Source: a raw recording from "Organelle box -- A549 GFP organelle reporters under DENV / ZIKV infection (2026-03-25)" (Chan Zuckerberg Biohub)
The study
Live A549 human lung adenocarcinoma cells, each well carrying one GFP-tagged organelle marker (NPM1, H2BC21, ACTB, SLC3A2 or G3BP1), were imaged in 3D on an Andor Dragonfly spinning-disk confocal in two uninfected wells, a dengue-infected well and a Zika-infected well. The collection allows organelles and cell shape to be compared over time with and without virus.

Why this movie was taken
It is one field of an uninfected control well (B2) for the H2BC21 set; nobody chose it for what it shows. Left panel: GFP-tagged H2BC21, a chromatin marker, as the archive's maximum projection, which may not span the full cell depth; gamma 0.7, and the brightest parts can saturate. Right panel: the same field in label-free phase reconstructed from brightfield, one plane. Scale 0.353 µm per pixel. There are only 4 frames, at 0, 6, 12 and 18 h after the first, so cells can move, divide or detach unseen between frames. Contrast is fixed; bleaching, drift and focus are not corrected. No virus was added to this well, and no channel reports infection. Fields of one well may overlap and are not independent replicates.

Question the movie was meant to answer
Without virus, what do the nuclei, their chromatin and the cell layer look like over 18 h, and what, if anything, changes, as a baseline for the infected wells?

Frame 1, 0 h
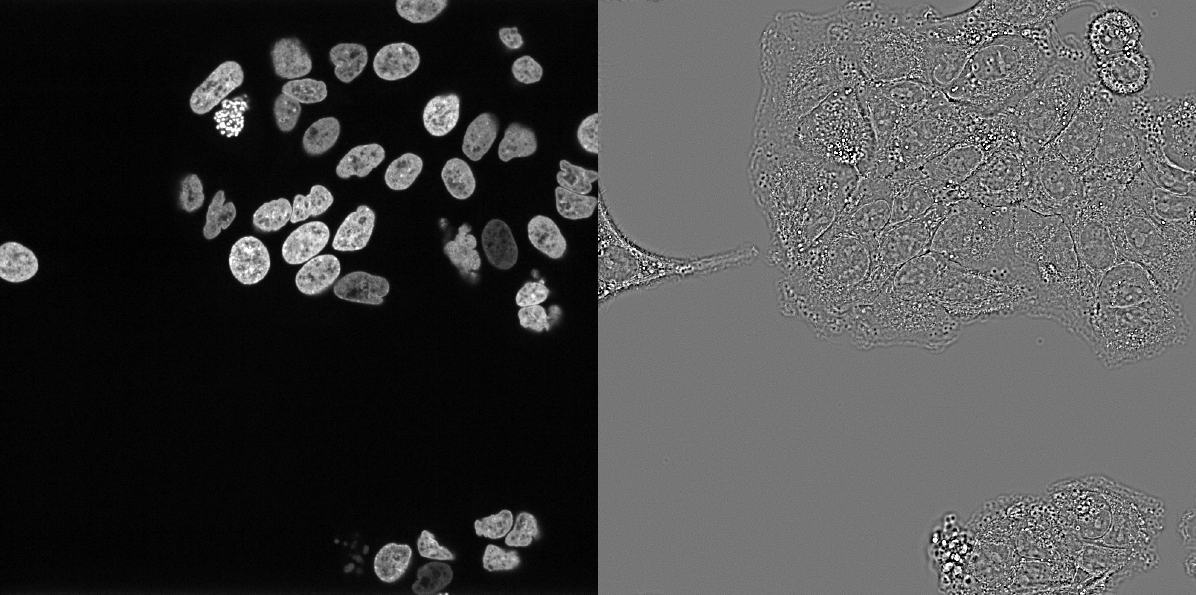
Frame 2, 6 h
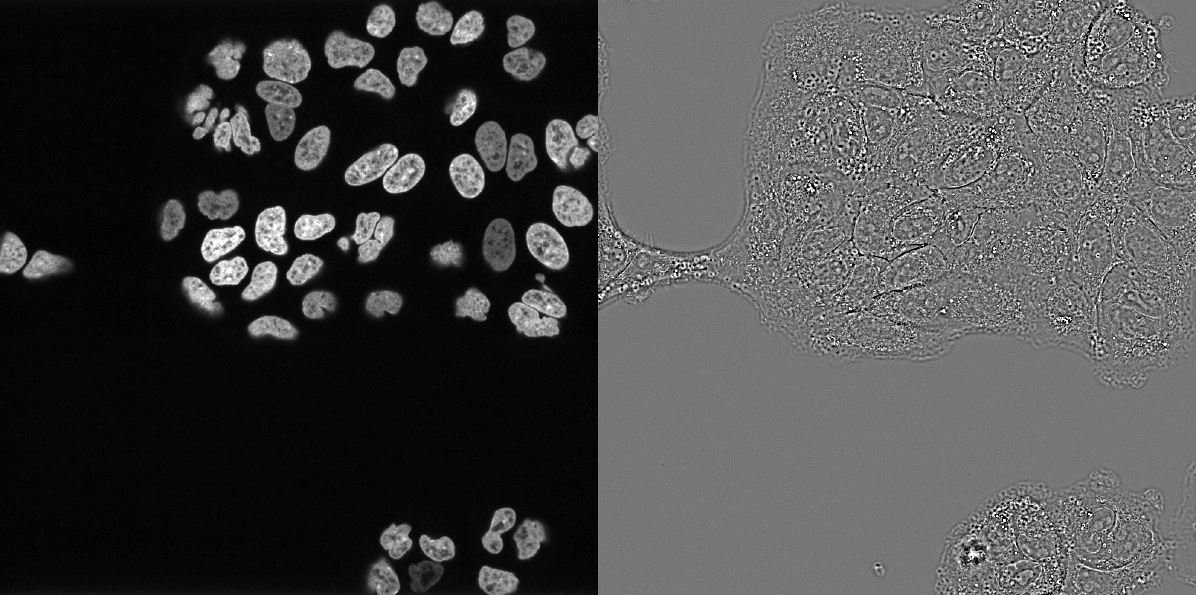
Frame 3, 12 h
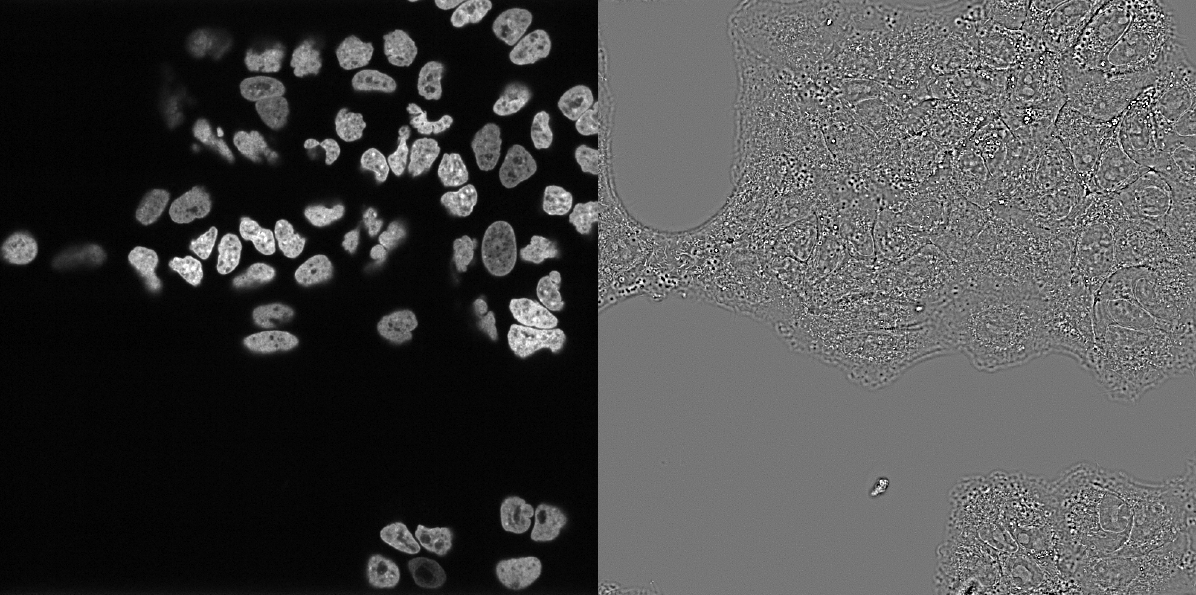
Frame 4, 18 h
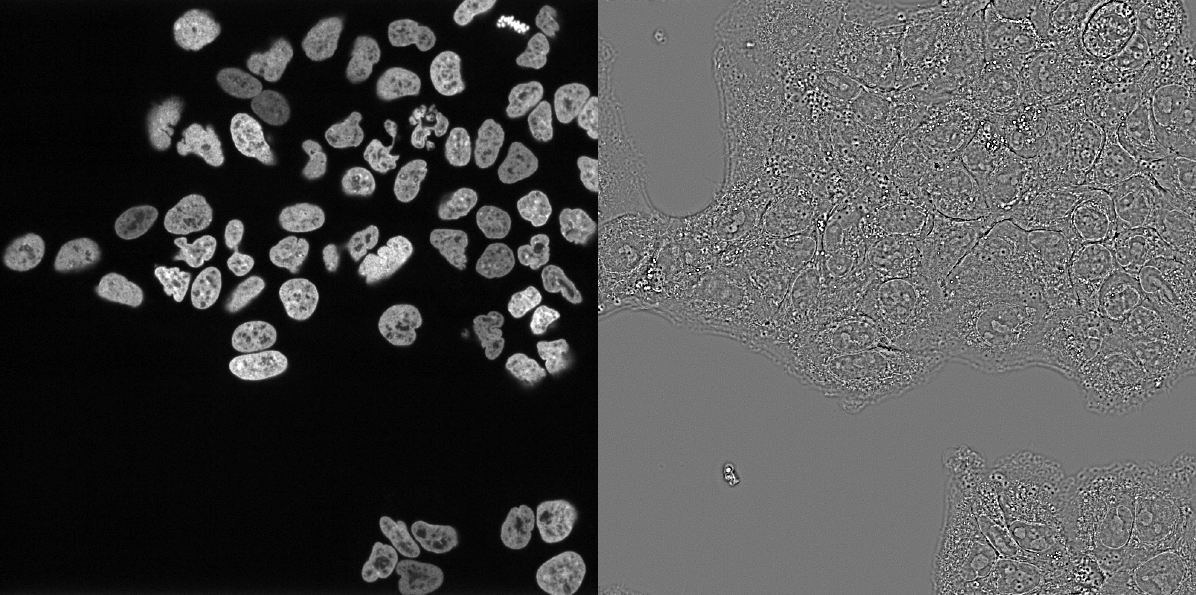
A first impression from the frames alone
Scattered condensed chromatin is followed by a multipart nucleus, whose small bodies are gone from view by 18 h. Frames: one cell holds many separate bright chromatin granules at 0 h. At 6 h several small and lobed nuclei of ordinary mottled texture lie there. At 12 h two ragged nuclei have small satellite bodies, and at 18 h larger, lobed or tailed nuclei remain without clear satellites. Established: decondensation to an interphase texture argues against apoptosis, and scattered chromosomes can form separate nuclei after slippage or faulty division. Inference: an uninfected cell may survive multinucleation and later merge, lose or hide its small chromatin bodies. Soft focus at this margin at 12 h and crowding by neighbours mean that merging is not shown.

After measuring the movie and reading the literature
Dividing cell gives lobed nuclei with small bodies
In one uninfected lung cancer cell caught in early division, lumpy nuclei and small side bodies are seen at the same place 6 hours later, and by 18 hours two larger nuclei remain without a clearly detached body, but nothing shows whether the small bodies merged, moved out of view or belonged to a neighbour.

What cannot be tested comes first. With four frames 6 h apart, a partial projection and no membrane marker, neither cell identity, cytokinesis nor fusion of bodies can be followed. Everything about this cell rests on one site.

Seen. At 0 h one nucleus is a compact cluster of about 34 bright granules. Two well-spread prometaphases elsewhere have 34 and 40, and metaphase plates 5-6. So this is ordinary early division, with no abnormality visible yet; "scattered" is too strong. At 6 h two main nuclei and several small bodies of interphase texture lie there, though only one small body is well separated from its surroundings. At 12 h two ragged nuclei have satellites, two of them clearly distinct (dips 178 and 54 grey). At 18 h two larger nuclei remain with no clear satellite, as the first reader wrote; one dim spot at the right nucleus may be a body or a soft protrusion. Focus is better at 18 h than at 12 h.

Inferred. The two nuclei are probably daughters of the 0 h cell. They are similar in intensity at 12 and 18 h. A phase line between them may be a border, but may be a nuclear rim. The left bodies at 6 h touch the neighbour's nucleus and may be its own. The projection could have produced the apparent loss: a body above or below the slab, or over a nucleus, would not be seen.

Controls. Of 14 other divisions followed to the next frame, 2 were followed by multipart nuclei, 1 of 3 in uninfected wells and 1 of 11 in infected wells; in one the parts touch, in the other ownership is uncertain. So the outcome recurs but is a minority one, and these numbers support no comparison by infection. Lobed nuclei occur in all six fields. Chromatin accounting and automatic detection of small bodies both failed their controls.

Literature. The record has no paper. The nearest opened paper follows micronuclei in HeLa H2B-GFP cells: most persist and 10-20% are reincorporated across mitosis. A review states that fusion with the primary nucleus was never observed. What is left as new is one A549 example.

Commitment: a spontaneous imperfect division into two daughters, about 60%; slippage or failed cytokinesis about 20%; neighbour ownership of some bodies about 30% (overlapping); interphase fusion about 4%, at this site. The use is as a baseline: in this uninfected field multipart, lobed nuclei occur without virus.

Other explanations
1. The neighbour supplies the left small bodies, about 30% (overlaps the best explanation). For: they abut it at 6 h with almost no dip (0.5-1 grey); the probable neighbour is knobbed at 18 h. The neighbour (773 units at 0 h, 241 at 6 h, 34 at 12 h, 426 at 18 h) may have left the slab or divided.
2. Mitotic slippage or failed cytokinesis giving one multinucleate cell, about 20%. For: many pieces at 6 h. Against: two dominant similar nuclei from 12 h; a possible line between them. No membrane marker.
3. Interphase fusion of bodies with a main nucleus, about 4%. For: the detached 12 h satellite at (219,131) has no clear counterpart at 18 h, when focus is sharper. Against: not seen happening; a review says it was never observed; loss from the slab or overlap explains it equally.
4. Death of the granular cell and replacement by neighbours, about 5%. Against: prometaphase-like figure, no shrunken cell or debris, interphase texture at 6 h.
5. Projection or focus decides which bodies are visible, about 50% as a contributor, not exclusive of the others.

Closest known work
Nearest, PMC7502055 (opened, passages): HeLa H2B-GFP, images every 10 min for 96 h, with untreated controls; most micronuclei persist, 10-20% are reincorporated, scored before against after mitosis. Same: live H2B-GFP fate of small chromatin bodies. Differs: HeLa, mainly etoposide, dense sampling.
PMC9968706 (opened, passages): other agents; persistence 74.7-88.9%, reincorporation 10.8-24.3%, extrusion and degradation rare.
PMC7289584 (opened, passages): review; lagging chromosomes form micronuclei; "we have never observed fusion of micronuclei with the primary nucleus"; discusses a possible tethered exception in Drosophila.
PMC2851613 (not opened, abstract): HeLa H2B-GFP under replication stress; micronuclei are kept up to one cell cycle; nuclear buds form.
PMC4562906 (not opened, abstract): multinucleation from failed mitosis in oncogene-induced senescence.
Left as new: only one uninfected A549 example, at 6 h sampling.

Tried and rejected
Chromatin conservation by GFP: failed on 3 other followed divisions, because mitotic pixels saturate and the slab is partial, and boxes may include neighbours.
Automatic detection of detached small bodies after 15 divisions: failed as a detector; it missed the visible multipart nucleus in other9 and flagged unrelated objects, so outcomes are by eye. The brightness finder for mitoses also caught interphase nuclei and missed two visible mitoses.
My first draft said a separate body persists at 18 h; the saddle test showed only a dim, shallow spot, so that claim is withdrawn.
Phase line as proof of cytokinesis: rejected, it may be a nuclear rim.
Field lobing (share of solidity below 0.93): main 0.13, 0.21, 0.39, 0.38; two other uninfected fields 0.10-0.33; three infected 0.11-0.47. Touching nuclei can inflate it.

